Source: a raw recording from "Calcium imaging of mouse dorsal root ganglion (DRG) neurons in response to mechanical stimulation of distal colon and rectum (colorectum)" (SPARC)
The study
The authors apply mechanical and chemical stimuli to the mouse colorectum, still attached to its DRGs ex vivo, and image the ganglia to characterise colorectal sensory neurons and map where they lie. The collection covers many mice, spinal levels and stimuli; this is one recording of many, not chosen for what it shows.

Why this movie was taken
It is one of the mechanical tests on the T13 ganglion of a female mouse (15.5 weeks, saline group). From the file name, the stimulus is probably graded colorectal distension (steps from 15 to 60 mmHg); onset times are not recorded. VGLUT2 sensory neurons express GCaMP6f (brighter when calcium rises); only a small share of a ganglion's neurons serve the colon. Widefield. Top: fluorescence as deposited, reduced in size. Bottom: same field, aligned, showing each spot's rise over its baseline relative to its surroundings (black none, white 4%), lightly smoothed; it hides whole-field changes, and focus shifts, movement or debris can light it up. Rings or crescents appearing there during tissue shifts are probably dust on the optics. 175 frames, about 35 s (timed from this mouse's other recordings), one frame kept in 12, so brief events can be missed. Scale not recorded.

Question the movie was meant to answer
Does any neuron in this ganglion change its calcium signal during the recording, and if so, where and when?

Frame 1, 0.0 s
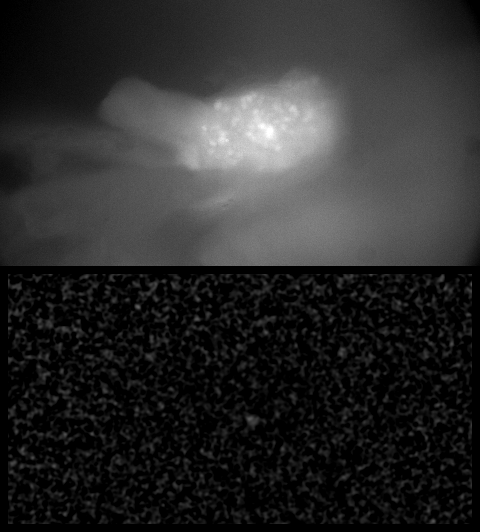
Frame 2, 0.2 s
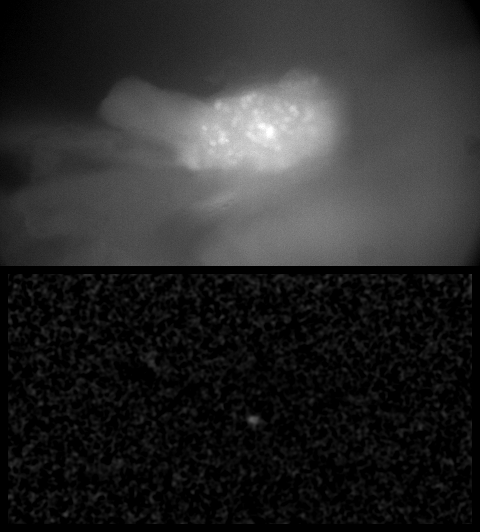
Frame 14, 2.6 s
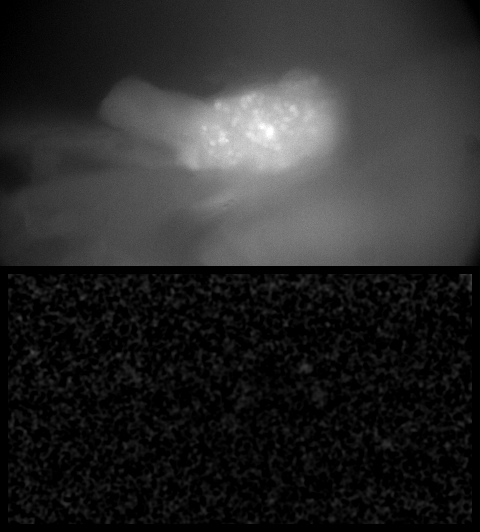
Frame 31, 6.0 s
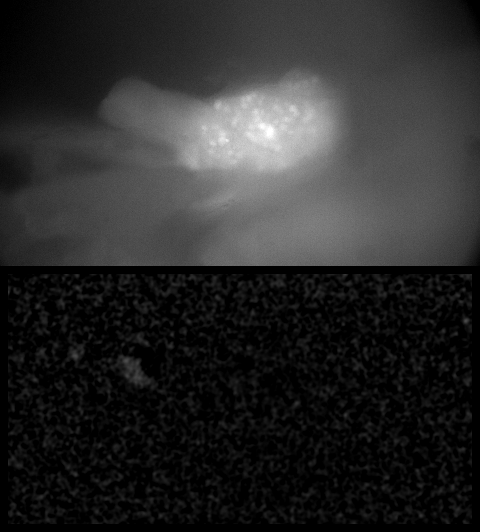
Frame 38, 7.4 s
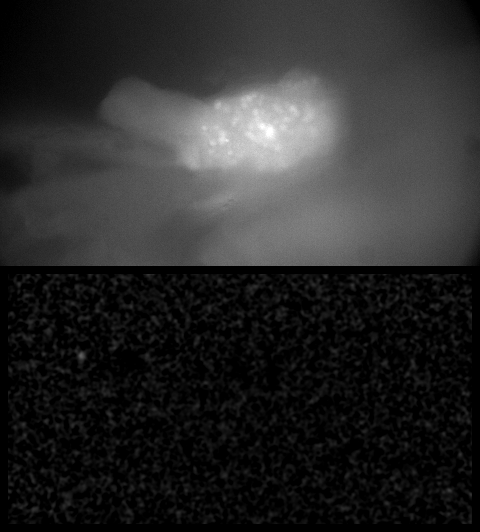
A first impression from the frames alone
One neuron gives four brief, irregular calcium pulses at the same site while most cells stay at baseline. Seen: compact pulses of 1-2% at 0.0-1.0, 5.0-5.8, 23.9-24.3 and about 30.2-31 s, all at one place, with baseline between them. The 5.0 s pulse rises within one sampled step and falls more slowly. Established: a fast rise and slower clearance fit a few spikes invading a soma. Inference: sparse background firing or intermittent mechanical drive. A held stretch should give longer or more regular firing. Per the notes the cell fires more in a fluid-flow recording, so a mucosal (shear-sensitive) afferent is possible.

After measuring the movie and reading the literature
A gut-nerve ganglion cell fires before any stimulus
One nerve cell in a mouse ganglion linked to the gut gives four brief calcium blips, two of them before the tissue motion that marks the first stretch of the gut, and in a second recording it fires three times before the likely start of fluid flow, so part of its activity needs neither stimulus.

The first reader saw one neuron at the lower margin of a T13 ganglion give four brief calcium pulses. All four are real. In the raw fluorescence, after two independent alignments and also without alignment, a spot about 9 pixels wide brightens by about 1.5-2.2% at 0.0, 5.0, 23.9 and 30.2 s; a matched filter finds those four events and no others. Simpler thresholds catch only the larger ones. None of 274 other sites in the ganglion gives four events, and inverted traces give none. The last pulse falls in a jittery stretch, but the other jittered frames show no rise. A rise in one or two samples and a fall within about a second fit one or a few spikes reported by GCaMP6f (the source group measured 1.3 s per spike). At five frames per second the spike count is unknown.

What drives the cell? No valve log or stimulus-free recording exists here, so this part is inferred. The tissue supplies a clock: in two other distension recordings it moves in four plateaus of about 5 s after a 5 s rest, and the main movie shows the same staircase about 2.5 s later, with steps near 7.5, 13.8, 20.4 and 26.9 s. On this clock two of four pulses precede distension, the first two steps evoke none, and the last two contain one each. With four events this is no evidence of suppression (p=0.20), and a weak high-threshold response remains possible.

The same cell, at the same pixels, gives about 13 pulses of up to 6% in the fluid-flow recording, which the first reader took as a hint of a mucosal afferent. Three of them precede the tissue shift near 5 s that the flow recordings share (p=0.0025, though weak in one of three). The rate before it and in the next 20 s does not differ (p=0.73). Against my reading, the largest pulses come after 5 s, and only one falls after 25 s, so flow may add to the firing. Other focal planes show one convincing pulse, which says little because the soma is probably out of focus.

The best reading is ongoing, irregular firing, whether or not the cell serves the colon. It is not unique: in 9 of 20 active site-recordings of this ganglion, about six cells, an event precedes the inferred onset. The source text read mentions no background firing. Spontaneous transients in sensory ganglia of inflamed mice are published (PMC11017743), so this is a new case of a known kind. A cell like this could be scored as mucosal, since 3% rises occur only in its flow run, but how the authors scored it was not tested.

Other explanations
1. Mucosal (shear-sensitive) afferent, the first reader's suggestion, alone or on top of ongoing firing: about 18%. For: about 13 pulses in the shear movie against 4 here, larger pulses after 5 s, near-silence after 25 s. Against: 3 pulses before probable onset, rate before and during not different (p=0.73), 2 pulses before distension here. Earlier or residual flow cannot be excluded.
2. High-threshold distension response: about 8%. For: single pulses about 3.4 s into steps 3 and 4, none in steps 1 and 2. Against: the two larger pulses precede any step, and one pulse per 5 s hold is little. In the other distension movies, different cells, 297,89 and 228,152, rise or burst repeatedly late in the staircase, so the method does see distension-like responses.
3. Motion, focus, dust or alignment artefact: under 3%. Against: controls in checks, and the same spot giving larger pulses in a movie with under 0.4 px motion.
4. Firing of a non-colonic neuron, or firing caused by dissection: sub-cases of ongoing firing that cannot be separated here.
5. Another cell above or below the plane: possible, since the soma is dim; it does not change the reading.

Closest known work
Nearest opened: PMC11017743 (passages): spontaneous calcium transients in mouse L4 DRG in vivo, confirmed by lidocaine block, in inflammatory pain models; says such activity is rare in healthy people. Same phenomenon; differs in level, indicator (GCaMP6s), in vivo, inflamed, and has the blocking test missing here.
PMC7991386 (opened): same group, preparation, indicator and stimuli; evoked transients and four classes. Differs: no ongoing firing found in the text read.
PMC6513768 (opened, passages): same method in L5-S1 ganglia, 791 colorectal afferents, single spikes over 3% that recover in 1-2 s. My search for 'spontaneous' and 'ongoing' found nothing.
PMC6288476 (opened, passages): review; about 33% of splanchnic colorectal afferents are mechanically insensitive. No ongoing-rate figure found.
PMC5835233 (seen in search only): ex vivo recording of colonic afferent nerves.
Left as new: only this example, in a T13 ganglion of a saline-group mouse in this ex vivo preparation, with the stimulus clock recovered from tissue shift.

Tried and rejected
A first ROI copied from bottom-panel coordinates missed the cell because the panels are offset; corrected against an event-triggered raw map. Centroid calculations returned nan and are not used. A 3.5-sigma onset detector was too strict for most pulses and was replaced by the matched filter. A neighbour at (257,147) active in lyr2 shear sits about 7 px away with a separate footprint, so it is not counted as the same cell. A moving spot at upper left in the main movie lies outside the ganglion and looks like drifting debris. Shear offset could not be timed from tissue motion. The idea that distension suppresses the cell fails: p=0.20.

